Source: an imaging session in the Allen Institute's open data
# What each flash leaves behind: grey-screen activity and adaptation through the upper layers of mouse visual cortex

A mouse watches a photograph flash on and off, and now and then a flash is left out. In this mouse's primary visual cortex (V1), a quarter of the neurons grew steadily more active during the blank. By its end, they had made the population, on average, as active looking at nothing as it was looking at the repeated photograph.

That resembles a signal of surprise, but its timing suggests something simpler. These cells sink to a low just after each image, start to climb at once, and are normally interrupted by the next flash. A missing image lets the climb run on.

Depth mattered throughout. The deepest cells responded in large numbers and kept responding to repeats, and half of them paused sharply after each image. Cells near the surface responded sparsely and lost half their response once an image was no longer fresh.

## The circuit and the experiment

Signals from the eye reach V1 through the thalamus and arrive most densely in layer 4. Layer 4 drives layer 2/3 above it, which passes its output to other cortical areas. Layer 1, at the surface, holds a scattering of inhibitory neurons among long-range axons.

This four-month-old female mouse made a fast calcium indicator, jGCaMP8s, in neurons of all types. The indicator was tethered to ribosomes to concentrate it in cell bodies. Eight stacked planes, each 400 µm wide, were imaged 9.5 times a second at depths from 36 to 330 µm, giving 2,641 neurons. The top plane lies in layer 1, and the bottom one is probably at the entrance to layer 4. Most of the cells should be excitatory, but the recording does not identify types. Activity is given as ΔF/F, the percentage rise in a cell's fluorescence over its baseline.

For an hour, one of eight natural images appeared for 0.25 s, followed by 0.5 s of grey. The image repeated several times and then changed, and a lick after a change earned water. There were 318 changes, the first five rewarded automatically, and 195 omitted flashes, with five minutes of grey screen before and after. In this training programme, this is the stage at which a trained mouse meets a new set of images.

The mouse worked for about 22 minutes, catching 39 of 95 changes (41%) while licking after 7% of unchanged flashes. It then caught one of the remaining 218. It also did not run, advancing less than five metres in the hour. Most of what follows therefore describes cortex in a still animal that has stopped responding. All measurements come from this one session.

## A quarter of the neurons climb when an image is missing

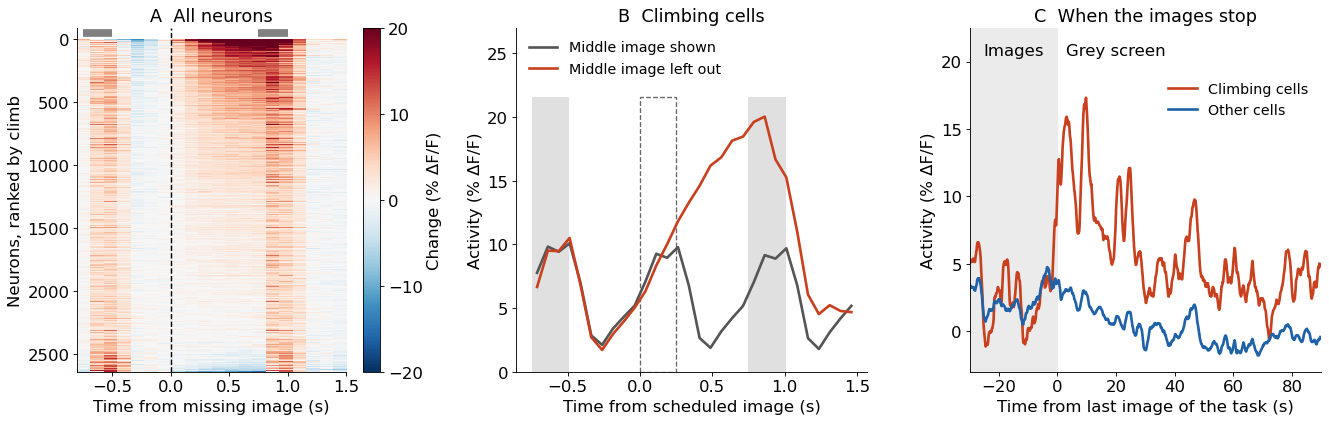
*A: all neurons around an omission, ranked on one half of the omissions and shown for the other. B: climbing cells with and without the scheduled image. C: the end of the task. Grey bars and shading mark images.*

During omissions, 684 neurons (26%) rose reliably by more than 5% ΔF/F, while only 1.4% fell by as much. Call the first group climbing cells. Their median rise was 9% ΔF/F and the largest was 91%. The same cells climbed in separate halves of the trials (correlation 0.91), and none met the criterion at randomly chosen times.

Movement did not produce the climb, since 28% of neurons climbed on trials when the mouse was still. Nor did glow from the surrounding tissue: 88% of climbing cells kept their rise when that glow was subtracted in full.

The climb was present within the first minutes of seeing the new images. It grew from 9% ΔF/F while the mouse worked to 13% afterwards, which could be mistaken for learning. But the mouse also moved more early on. With the mouse still, the values were 12% and 14%, not reliably different.

Inhibitory neurons of the VIP class are known to ramp during omissions of familiar images in this task, but showed little such activity with novel ones (Garrett and colleagues, eLife, 2020). Here the climb accompanied new images and involved far more cells than that small class could supply. Many climbing cells are very likely excitatory.

## The climb looks like a rebound from the last flash

Three observations argue against a signal triggered by the missing image.

First, it starts too early. Climbing cells reached their lowest point, about 2% ΔF/F, some 0.2 s after the previous image ended. They had risen to about 5% when the next image was due, and they continued smoothly to 18%. In 71% of them the rise was detectable in the ordinary gaps between flashes, when nothing unexpected had happened.

Second, these cells leaned more towards a blank screen than others did. Of the climbing cells, 57% were more active during the opening grey period than during the first five minutes of images, against 25% of other cells. Across all neurons, that preference predicted the later climb with a correlation of 0.38. At the end of the task the shares were lower, 37% against 12%.

Third, the activity outlasts the moment of surprise. When the task ended, climbing cells averaged 13% ΔF/F over the next ten seconds, and took about half a minute to settle. They had averaged 7% during the task, and 4% in its last minute, when the mouse had been moving in long bouts. Other cells did not rise. This happened only once, so the duration is approximate.

Yet images did not simply silence these cells. About half were excited by at least one image, and about half were suppressed by at least one. On average they went on rising during a flash, to about 10% ΔF/F, and fell only as it ended.

Nor is the climb a plain return to rest. Late in an omission the cells averaged 16% ΔF/F, above their level in either long grey period (about 9% before the task and 5% after, though slow drift blurs these levels). They appear to overshoot. A plausible mechanism is a rebound from suppression that outlasts the flash. A slow response to the image's disappearance, or an expectation that builds gradually with time, cannot be excluded.

The climb was similar whichever image was missing, ranging from 10% to 15% ΔF/F. The preceding image could still be identified from the population late in the gap on 53% of trials, where chance is 12.5%. Leftover calcium from the last flash could account for that, so it is weak evidence for a memory or prediction.

Electrode recordings in the same task also found that visual cortical firing ramps straight through the expected time of an omitted image, and more steeply when the image is novel (Nitzan and Buzsáki, Science Advances, 2025). This session shows a similar ramp, and how such cells are spread through the upper layers.

## Excitation and suppression both grow with depth

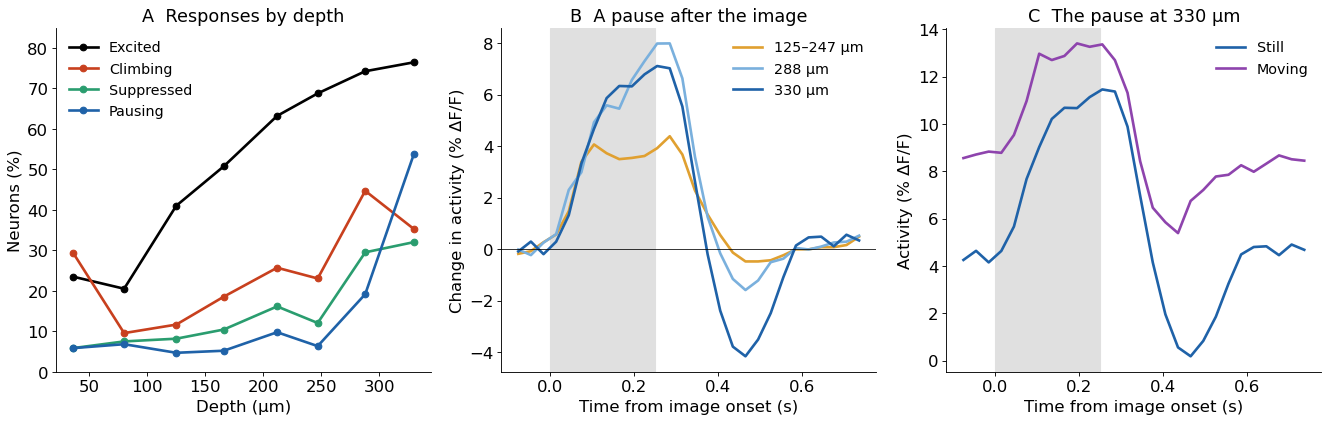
*A: the share of neurons showing each behaviour; a cell can show several. B: mean response to a repeated image (shaded) in the still mouse. C: the deepest plane during stillness and movement.*

Because so many cells drift upward between flashes, a rise during an image need not be caused by it. Omissions show what each cell would have done anyway. Judged against them, 60% of neurons were excited by at least one image by more than 5% ΔF/F. Judged against the moment before the flash, the figure would have been 73%.

Responses rose within 0.1 s and were selective: 62% of excited cells answered only one or two of the eight images. The excited share grew from 21% at 80 µm to 76% at 330 µm. A similar gradient is known for grating stimuli (O'Herron and colleagues, eNeuro, 2020), and it fits the idea that dense thalamic drive becomes a sparser code above layer 4.

Suppression followed the same slope. At least one image held 17% of neurons more than 5% ΔF/F below their omission level, a definition that favours climbing cells. The share was 9% in the top four planes and 31% in the bottom two, and the slope remained when judged against the moment before the flash. Climbing cells made up 10% at 80 µm and peaked at 45% at 288 µm. Stronger drive probably recruits stronger local inhibition, although suppression is also easier to see in cells with more ongoing activity.

The 45 strongest climbers, with rises above 25% ΔF/F, stood apart. They occurred at every depth. Images held 42 of them below their omission level, beginning about 0.1 s after onset, and excited only six. About three quarters of those that could be assessed were also activated by movement. That combination resembles VIP neurons, but with familiar images rather than new ones, so the identification is a guess. The sparse layer 1 plane had 10 climbers among its 34 cells, a larger share than the planes just beneath it.

## The deepest cells pause after each image

At 330 µm, activity did not simply decay when an image ended. It plunged below its between-flash level, bottomed out 0.21 s after the image disappeared, and recovered by 0.35 s. The dip averaged 4% ΔF/F, more than half the size of the preceding response.

A pause of at least 3% ΔF/F occurred in 54% of cells at that depth. Just 42 µm higher it occurred in 19%, and in the shallower planes in 7%. The pause followed all eight images and was as clear while the mouse worked as after it quit. It also appeared in 47% of the deepest cells that did not climb, so it is more than the foot of the climb. The surrounding tissue dipped too, but about three quarters of the cells' dip survived its full subtraction.

Movement made the pause shallower and briefer. The dip bottomed out earlier, at about 3% ΔF/F, and had shrunk to 1.9% by the moment it reached 4.1% during stillness. It was back to full size within about two seconds of the mouse settling.

For calcium to fall below baseline, ongoing firing must drop. The steep dependence on depth suggests a brief withdrawal of thalamic input, felt most by the cells that receive it directly. Mouse V1 has a state-dependent 3–5 Hz rhythm tied to the thalamus (Nestvogel and McCormick, Neuron, 2022), and the pause lasts about as long as one of its cycles. That link is a guess. No sustained rhythm was evident here, the imaging rate is marginal for seeing one, and local inhibition could produce the same dip.

## One flash does the adapting, most of all near the surface

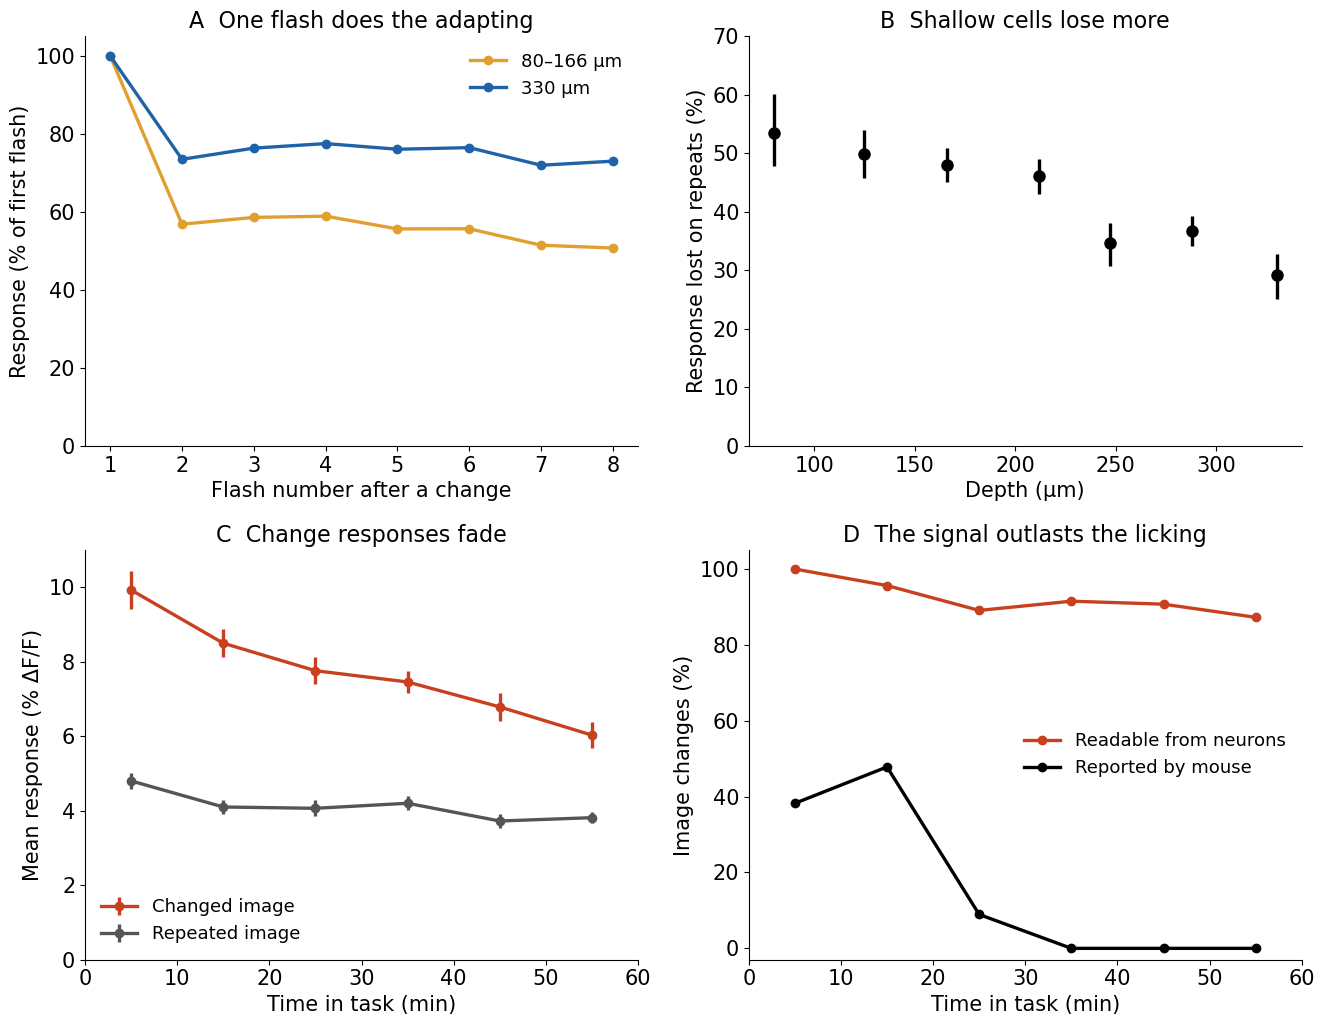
*A: responses of excited cells to their preferred image. B: the loss on the fifth and later flashes, with 95% intervals across cells. C: mean responses of all neurons, with standard errors. D: changes detected from the population and by the mouse.*

An excited cell's preferred image evoked on average 36% ΔF/F on its first flash after a change. The second flash evoked 63% of that, and the eighth 60%. Nearly all the adaptation was therefore in place after one quarter-second exposure. Across all images, 41% of neurons responded reliably more to changes than to repeats, and fewer than 1% did the reverse.

The loss on later repeats was 53% at 80 µm, 46% at 212 µm and 29% at 330 µm. This gradient held in the still mouse, before and after it quit, and among cells with similar response sizes. The absolute loss depends on how lingering calcium is treated, with the second flash retaining between 48% and 79% of the first. Under every treatment, shallow cells lost more.

A change mainly enlarged responses that cells already had. In the upper planes, a cell that gave 13% ΔF/F to a repeated image gave 25% when it was fresh, whereas a cell that barely responded gained only about 1% ΔF/F. The advantage was present within the first 0.1 s. It also largely survived an omission: after 1.25 s of grey, non-climbing cells had regained less than a third of their lost response.

These properties fit depression of the synapses that the image has just used. If each relay loses a fraction of its strength, the loss compounds on the way up from layer 4. A different image uses fresher synapses and stands out, with no need for a dedicated comparing circuit. Synapses were not measured, however, and image-specific inhibition could also explain the result.

## The change signal fades but outlasts the mouse's interest

Between the first and last ten minutes, the mean response to a change fell by 39%, from 9.9% to 6.0% ΔF/F. The response to repeats fell by only 21%, from 4.8% to 3.8%. The decline was steepest early and showed no step when the mouse quit.

A deteriorating recording is an unlikely cause. The focal planes drifted less than 3 µm, and although the fields dimmed by 5–9% and cell bodies by about 10–20%, the omission climb did not shrink. Growing familiarity with the images is a plausible cause, but any fall in thirst or arousal ran alongside it and cannot be separated from it.

What remained was ample for the task. After the mouse quit, a simple weighted sum of the neurons' activity detected 89% of changes on trials it had not been fitted to, with 5% false alarms. A readout of image identity built from the first 15 minutes was 99% correct in the last 15.

While the mouse was working, caught changes evoked only slightly more activity than missed ones, 9.4% against 8.4% ΔF/F. That difference was reliable by one measure and not another, and it was not detectable in the first 0.18 s, before most movement. The mouse's failure to lick most likely arose beyond V1, in motivation or decision.

## Rocking in place is enough to shift half the cells

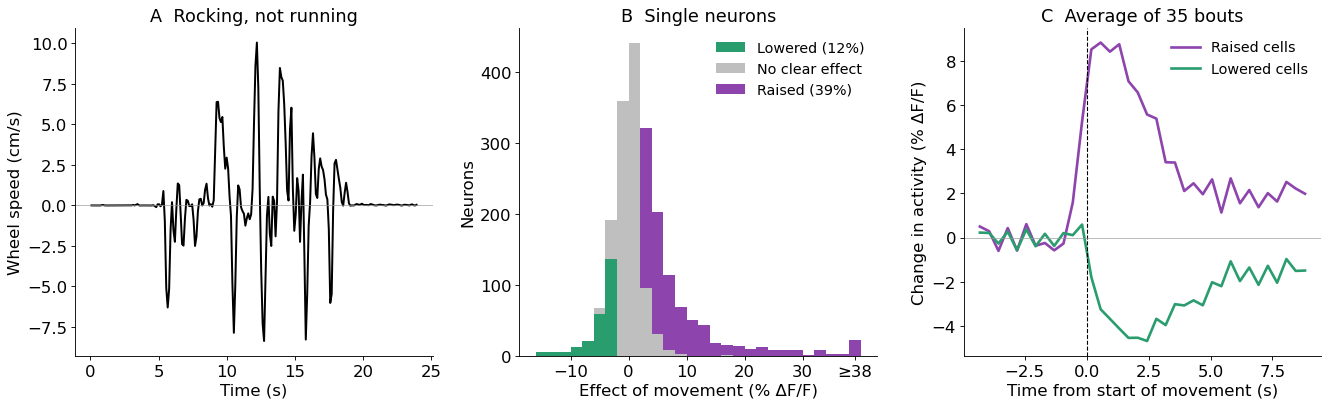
*A: wheel speed in one long bout. B: the effect of movement on each neuron. C: time course in raised and lowered cells around bouts without licking.*

The mouse rocked the wheel back and forth, for about 11% of the task. A typical bout without licking lasted three seconds and covered 4 cm, with almost no net travel.

With image and time in the session accounted for, this movement raised activity in 39% of neurons and lowered it in 12%. The median effects were +6% and −4% ΔF/F. These figures cover the 2,040 cells away from the edges of the field, where tissue motion appeared to mimic suppression. Each cell's effect was consistent between early and late parts of the session (correlation 0.88) and partly carried over to movements on a grey screen (0.56).

Raised cells began to rise a quarter to half a second before wheel movement was detected and peaked within the first second. Lowered cells sank more slowly, reaching their minimum after about two seconds. That order would fit a movement or arousal signal exciting one group, followed by inhibition of the other.

Movement lifted activity between flashes, by 2.5% ΔF/F in the upper six planes and 4.4% in the bottom two. On top of that lift, responses to preferred images grew by about 20% in the upper planes and not measurably in the deep ones. An earlier survey found that fidgets affected all layers alike and were independent of visual processing (Ramadan and colleagues, eNeuro, 2022). In the upper planes, this mouse's rocking acted more like a mild form of running, which is known to amplify visual responses. Pupil size was not available, so movement and arousal remain entangled.

Long bouts also left a wake. After nine of ten bouts lasting over seven seconds, population activity 8–20 s later was below its earlier level, falling on average from 6.1% to 3.3% ΔF/F. The surrounding tissue dimmed as well, so increased blood flow absorbing light is as plausible as a real lull in firing.

## What this suggests about the circuit

In this column of cortex, each flash excites a selective set of cells, weakens their response to the next identical flash, and leaves a partly overlapping set at a low from which it climbs in the blank. Activity therefore rises both when the image changes and when it fails to appear. Both rises could be read as surprise, yet both can plausibly arise from the after-effects of the previous flash. Varying the interval between images would test this: a rebound should stay tied to the last image, whereas an expectation should shift with the learned rhythm. In mice passively receiving audiovisual stimuli, such a test favoured relaxation from the last stimulus (Huang and colleagues, Science Advances, 2026).

